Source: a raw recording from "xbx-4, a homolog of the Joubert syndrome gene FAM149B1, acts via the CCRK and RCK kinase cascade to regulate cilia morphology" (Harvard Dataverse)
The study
The authors film GFP-tagged XBX-4 in sensory cilia of live worms, wild type or dyf-18 mutant (DYF-18 is the worm CCRK kinase), in AWA, amphid and phasmid neurons.

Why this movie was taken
It is one of several wild-type AWA recordings in a collection made for kymographs and particle velocity measurements. All recordings were deposited, including those filed as not moving or discarded, and which group this one belongs to is not stated. It shows the head, imaged at the cilia of the AWA olfactory neuron. Grey is XBX-4::GFP (488 nm), from a gpa-4-derived AWA promoter (promoter and tag order inferred from the file name); dendrites and autofluorescence may also appear. Single plane, one panel, 210 frames about 0.301 s apart (0 to 62.9 s), 512 x 512 px, 0.133 µm per pixel. No stimulus is recorded; age, immobilisation and body orientation are unknown. Lightly smoothed, fixed contrast, gamma 0.64; bright spots may clip. No bleach correction. Probably motion-aligned before deposit, so shifting black edges and whole-image jumps or rotations can be artefacts.

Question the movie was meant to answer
Where is XBX-4::GFP in wild-type AWA cilia, and does any of it move along them; if so, in which direction and how fast?

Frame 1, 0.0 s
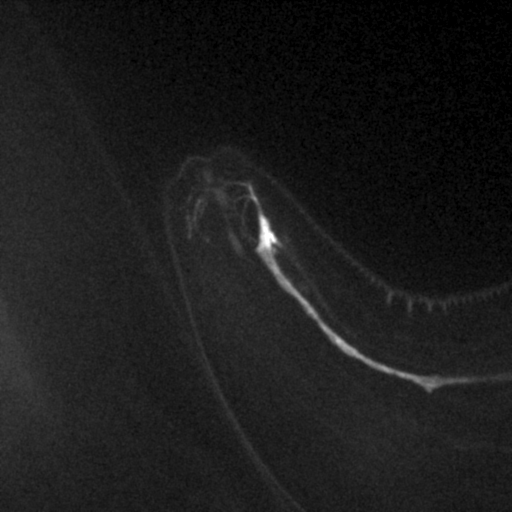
The AWA olfactory neuron sends its dendrite to the nose, where it ends in a cilium that detects attractive odours such as diacetyl through the receptor ODR-10. In electron microscopy, a single AWA cilium leaves one transition zone and then divides into as many as 80 fine branches that spread into neighbouring lips (PMC3965213). In worm cilia, kinesin-2 motors carry intraflagellar transport trains toward the ciliary tips while dynein-2 brings them back. FAM149B1, the human homolog of XBX-4, is linked to Joubert syndrome, so the recording asks whether XBX-4 rides such trains or stays put.

XBX-4::GFP fills the distal dendrite, including two small swellings farther back, and is strongest at the dendrite's end, roughly 5 µm long, probably the periciliary compartment and ciliary base. The brightest points of that pool clip, so their brightness is a lower limit. Ahead of it a thinner, dimmer process runs about 4 µm toward the nose, bends and gives off faint filaments, as expected for a branched AWA cilium; XBX-4 therefore appears to enter it. Fainter streaks across the head could be the partner AWA cilium or mouth cuticle. The faint body outline is probably autofluorescent cuticle. One frame cannot show transport; at a typical worm rate of about 1 µm/s, a train would advance about 0.3 µm per frame.

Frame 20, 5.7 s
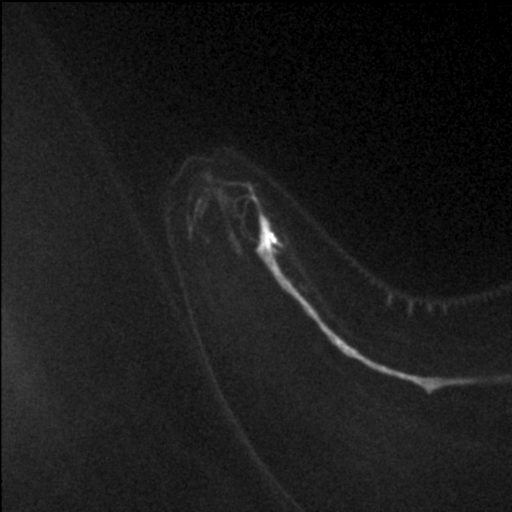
AWA keeps XBX-4 in the same places over these 6 s, but the pool and the cilium do not hold the same brightness. The pool at the dendrite's end loses about 15% within the first 5 s and the process ahead of it loses a little more, while the short side projections brighten and the distal dendrite does not dim. Tissue autofluorescence falls only about 3%, so bleaching alone is too slow. Pool and process dim together, and neighbouring parts of the same compartment change in opposite directions, so a small tilt through focus is likelier than XBX-4 leaving the ciliary base. The dendritic swellings stay put, so they look like local widenings of the neuron rather than travelling cargo.

The distal stretch beyond the bend and the fine side filaments keep their course, and neither gains enough to account for the loss behind them. No discrete particle can be followed along the cilium. At about 1 µm/s a train would need roughly 4 s to cover the segment before the bend; faint trains could still be hidden by diffuse XBX-4.

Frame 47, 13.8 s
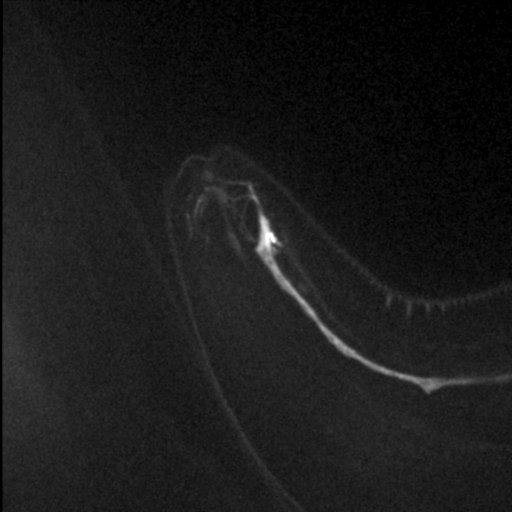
AWA keeps XBX-4 in the same places for another 8 s, so the protein looks more like a standing pool than a wave of cargo. The accumulation at the dendrite's end, its side projections and the two dendritic swellings stay fixed, and the pool no longer dims as it did at the start. The thin process ahead remains labelled up to and past its bend. The middle of the dendrite loses about 5%, close to the loss of tissue autofluorescence, while its last several micrometres do not dim. Slow bleaching with slight focus differences fits that better than XBX-4 leaving one compartment for another.

The fine ciliary filaments change more: an outer filament across the mouth becomes faint and broken, losing about a third of its signal. With no clear spot advancing along it, a small tilt of this thin branch through the focal plane probably explains this. Trains are not excluded: faint ones could still be hidden in diffuse XBX-4.

The cuticle on the inside of the head's bend keeps the same small folds and shifts by less than half a micrometre, so the worm is nearly holding its posture.

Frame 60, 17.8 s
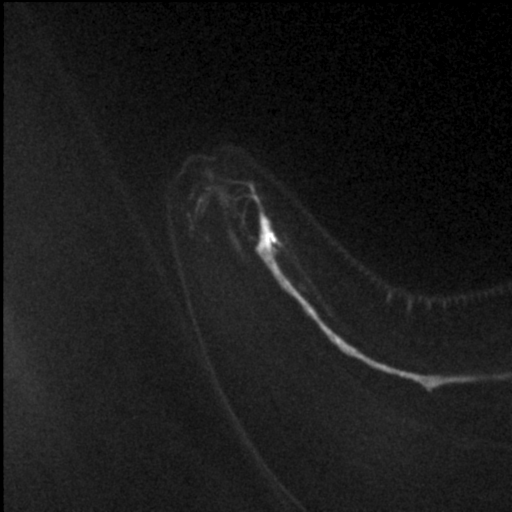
AWA still holds XBX-4 in a stationary pool at the dendrite's end, with no net shift toward the cilium or back into the dendrite over these 4 s. The bright accumulation, its short projections and both dendritic swellings keep their shapes and places. That is about one transit of the segment before the bend for a train at 1 µm/s, yet no distinct spot can be followed along it. Slow turnover or faint, closely spaced trains could still leave the distribution this steady.

The finer processes need not all point toward the nose. One curved filament leaves the process just behind the bend and arches away from it, and a second turns back from the same place to the rear of the pool, closing a loop; both were already faintly present at the start. A very thin line also runs rearward beside the dendrite from near the projections. Its contrast does not change over these seconds, so it is a fixed structure rather than one filling with XBX-4. It may be a backward-directed AWA branch, but a neighbouring structure is possible.

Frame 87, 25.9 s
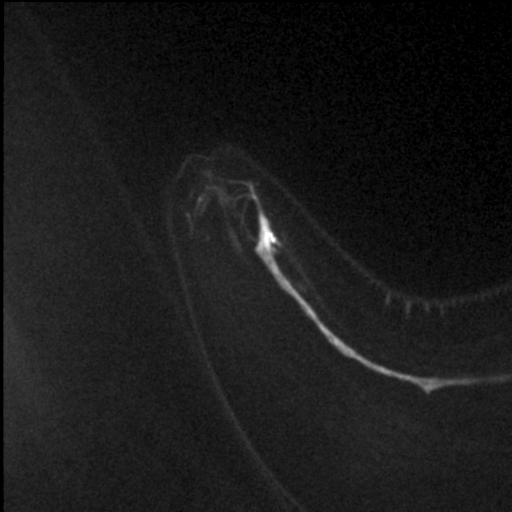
AWA still keeps XBX-4 in place, although the pool at the dendrite's end brightens by about 15% around 20 to 22 s and falls back by 25.9 s. The side projections dim as the pool brightens and recover as it fades. The lips and the rear swelling shift by 0.2 to 0.35 µm around the same time, so a brief tilt of the head through focus explains this better than a pulse of XBX-4 arriving at the base. Nothing spreads from the pool into the cilium. These 8 s are about twice the time a 1 µm/s train would need for the segment before the bend, and no particle can be followed along it, though faint trains could be hidden.

The branching is easy to read: fine filaments leave the process just behind the bend, and others nearer the nose form an arch with two rearward arms on the far side of the mouth. Wild-type AWA branches are known to spread into neighbouring lips (PMC3965213), but those arms could equally belong to the partner AWA. The thin line beside the dendrite keeps its course and contrast, as a fixed process would.

The same four cuticle folds stand on the inside of the bend, blurred around 22 s and sharp again by the end, in step with the tilt.

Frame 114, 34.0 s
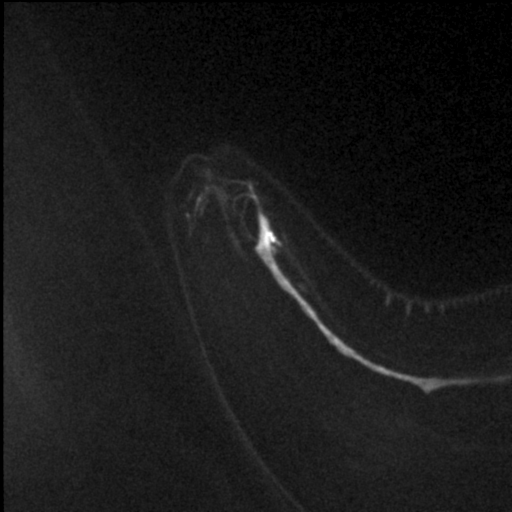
AWA shows no transfer of XBX-4 between compartments over another 8 s. The pool at the dendrite's end and the process ahead of it both dim, by roughly 13 to 20%, while the side projections and the last micrometres of the dendrite do not. Autofluorescence falls only about 2%, so bleaching alone cannot explain an uneven loss this large, and no other part of the cell gains in return. Slow drift of the head through focus is the simplest reading. Both swellings hold their places.

Just behind the bend, the fine branch that turns back toward the pool still closes a small loop, supporting a highly branched cilium. It keeps its course and nearly the same brightness, so there is no sign of growth or filling. On the outer rearward arm of the arch, a small bright point stands out near 34 s. It stays where it is on the filament, so it is probably a bend, a crossing or a local accumulation rather than a train.

The thin line beside the dendrite stays in place, with a faint speck between them that also stays put. Directed transport remains undetected, not excluded.

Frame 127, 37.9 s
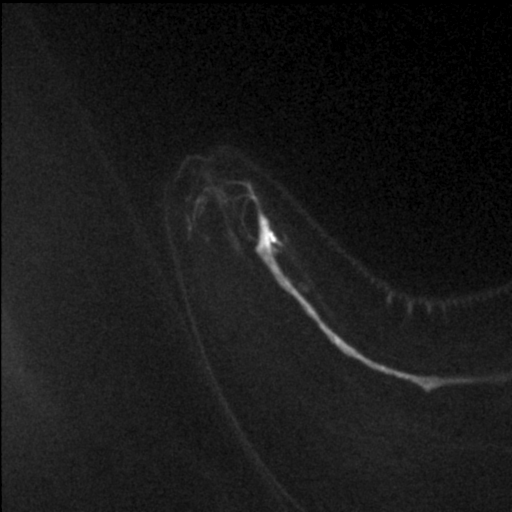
AWA keeps the bulk of XBX-4 where it was. Over about 4 s, roughly one transit of the segment before the bend at 1 µm/s, the pool at the dendrite's end, its projections and both swellings hold their places, and no spot can be followed into the cilium. Retention or balanced exchange still fits best.

The fine branches behind the bend keep their layout: one filament turns back close to the main process and rejoins the pool's rear, while a separate strand leaves the process toward the arch. They are two branches that start close together. The clearest change is on the arch's outer rearward arm. Its bright point dims abruptly near 37.5 s, just as the rest of the arm brightens into a more continuous filament. The point does not slide along the arm as it fades, and the cuticle shifts by a few tenths of a micrometre over the same seconds, so a change of focus is likelier than cargo spreading out.

The line beside the dendrite and its speck stay put, with no reliable change in contrast.

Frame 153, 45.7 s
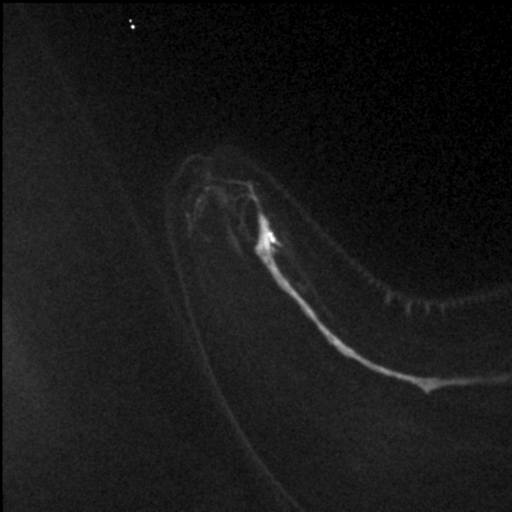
AWA again shows no directed movement of XBX-4 over these 8 s, about two transits of the segment before the bend at 1 µm/s. The pool at the dendrite's end and the process ahead of it sink to their dimmest around 41 to 45 s, while the side projections keep nearly all of their signal and the dendrite does not gain. That uneven loss again points to the pool and the process before the bend leaving best focus. Shapes and places are unchanged, and no spot can be followed into the cilium. A largely retained or slowly exchanging pool still fits, though faint trains hidden in diffuse XBX-4 would be missed.

The arch's outer rearward arm stays bright until about 43 s and then fades, without an advancing spot and with no gain in the inner arm that would suggest XBX-4 passing from one to the other. The line beside the dendrite becomes a little clearer for about 2 s near 44 s, over a few micrometres at once, which fits a fixed process brushing the focal plane.

The two sharp points outside the worm appear only at the last moment and are probably detector hits or debris, not XBX-4 particles.

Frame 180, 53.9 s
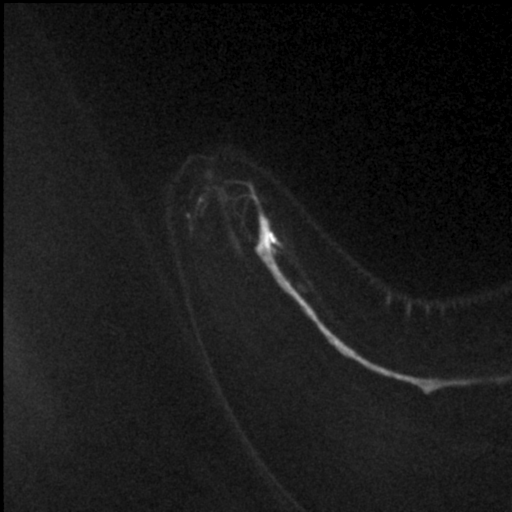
AWA shows no transfer of XBX-4 between compartments over these 8 s. The pool at the dendrite's end steps up by roughly 15% near 46 to 47 s and then stays level, just as the cuticle shifts by about 0.3 µm, so a small head movement has probably brought it back toward focus. The pool keeps its shape and projections, both dendritic swellings stay put, and no spot can be followed into the cilium. A retained or evenly exchanging pool remains the best reading, with faint trains not excluded.

Past the bend, the strand keeps its course, with a second fine arch just behind it, so several thin branches probably overlap here at different depths. On the arch's outer rearward arm, the small bright point stands out again from about 46 s, close to where it was before. A spot that dims and returns in nearly the same place as the head moves is likelier to be a bend, a crossing or a fixed accumulation than cargo.

The line beside the dendrite is at its faintest here and flickers no more than noise would allow, while its speck stays. The two points outside the worm vanished at once, confirming that they were not XBX-4 cargo.

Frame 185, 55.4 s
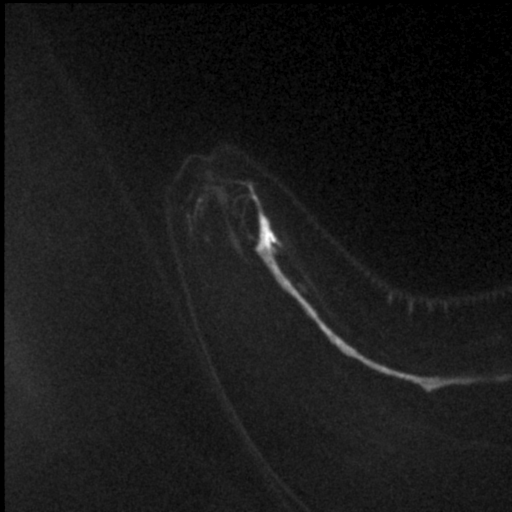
AWA's head moves during these 1.5 s, and the pool and cilium brighten as it does. From about 54.5 s the cuticle begins to shift by a few tenths of a micrometre, and the pool and the process before the bend start to brighten together. They reach the halfway point of their rise within about 0.3 s of each other, over some 6 µm. A front of XBX-4 travelling at 1 µm/s would need about 6 s for that distance, so this is movement through focus rather than protein entering the cilium.

The stretch is followed closely enough that a 1 µm/s train would advance only 0.3 µm at a time, and none can be tracked before the bend. The brightening would mask a faint one, however, so this is a poor interval for judging transport. The dendritic swellings keep their places on the neuron.

The bright point on the arch's outer rearward arm dims where it sits, and a faint point farther back on the inner side has no path connecting it to the arm, so they are not evidence of transport.

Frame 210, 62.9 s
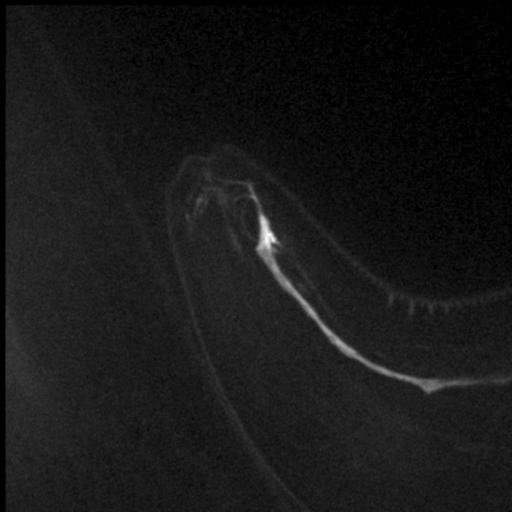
AWA first completes the head movement begun a moment earlier. By about 57 s the cuticle has shifted about 0.6 µm, the pool is about a quarter brighter than at 53.9 s, and the process before the bend shows almost twice its signal above background. At the same time the side projections and the strand past the bend dim. Parts of one neuron thus brighten and dim together with the movement, and from about 61 s the changes partly reverse, which fits focus far better than XBX-4 surging into the cilium. Both swellings keep their places on the dendrite. A sharp point near the rear swelling at 59.0 s appears only once, so it is probably a detector hit.

Across 63 s, XBX-4 is concentrated at the probable ciliary base and present in the fine branches. Along the process before the bend, followed through every frame, no track slopes toward the tip or the base. Regular trains at 1 µm/s carrying a tenth of the local signal should have shown, as should a single one carrying about a third; fainter or rarer ones could be hidden. There is therefore no measurable direction or speed. Retention or balanced diffusive exchange would fit, and bleaching recovery could test turnover.

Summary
AWA is an olfactory neuron whose dendrite ends at the nose in a branched, odour-sensing cilium. In worm cilia, kinesin-2 and dynein-2 carry intraflagellar transport trains outward and back; the movie asks whether XBX-4 joins them.

At 0.0 s XBX-4::GFP fills the distal dendrite, concentrates at its end, probably the periciliary compartment and ciliary base, and extends dimly into a bent process with fine branches. This layout lasts to 62.9 s: the pool, its side projections, the branches and two dendritic swellings stay in place. Bleaching is modest: autofluorescence loses about a fifth, the middle of the dendrite about a tenth, and its last micrometres almost nothing.

Brightness at the ciliary base varies more. The pool and process dim at 0 to 5 s and again toward 41 to 45 s, and the pool brightens at 20 to 22 s. From 54.5 to 57 s both brighten sharply while the side projections and distal strand dim and the cuticle shifts about 0.6 µm. No front moves along the process, so small head movements through focus probably explain these swings. Retention, or balanced exchange between dendrite and cilium, could maintain such a pool; the movie cannot separate them.

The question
The movie answers this partly. Location is fairly clear: XBX-4 is strongest at the probable ciliary base, present in the distal dendrite, and weaker in the ciliary process and branches (0.0, 34.0 and 62.9 s). Without a ciliary marker, the base remains inferred.

I saw no directed movement, so no direction or speed can be given. Along the 4 µm before the bend, followed through all 210 frames, no track slopes either way. Regular 1 µm/s trains carrying a tenth of the local signal, or a single one carrying about a third, should have shown; fainter or rarer ones remain possible. The bright point on the outer arch (34.0, 53.9 s) stays in place. By contrast, a dyf-18 recording from the same collection, read the same way, shows clear XBX-4 tracks at roughly 0.7 to 1.5 µm/s. XBX-4 can therefore move in AWA cilia, but one movie of each kind cannot show that the genotype makes the difference.

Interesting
1. The presumed periciliary pool carries short side projections throughout (0.0 to 62.9 s). They dim when the pool brightens, so they probably lie at another depth. Electron microscopy places AWA's ciliary branches beyond a single transition zone (PMC3965213), and extra branches grow from the AWA periciliary membrane after prolonged loss of transport (PMC11593760), so membrane protrusions are likelier than ciliary roots. I am confident that they persist, less so of what they are. A membrane marker with a transition-zone marker such as MKS-5, imaged as a z-stack, would tell.

2. Two dendritic swellings, roughly 15 and 29 µm behind the pool, stay fixed on the dendrite, and the rear one is pointed on one side. They could be local widenings, branch stumps or strain from head bending. Persistence is certain; the cause is a guess. A soluble red protein would show whether XBX-4 is enriched or merely fills the extra volume, and straightened worms would test strain.

3. A thin line runs beside the dendrite for more than 10 µm from near the projections, with a stationary speck between them (34.0 and 53.9 s). It may be a backward AWA branch, or the dendrite of a neighbour; the gpa-4 promoter is also active in ASI (PMC8377519), although the shortened AWA version should avoid it. Confidence is low. Two-colour z-stacks, or electron microscopy of the same head, could identify it.

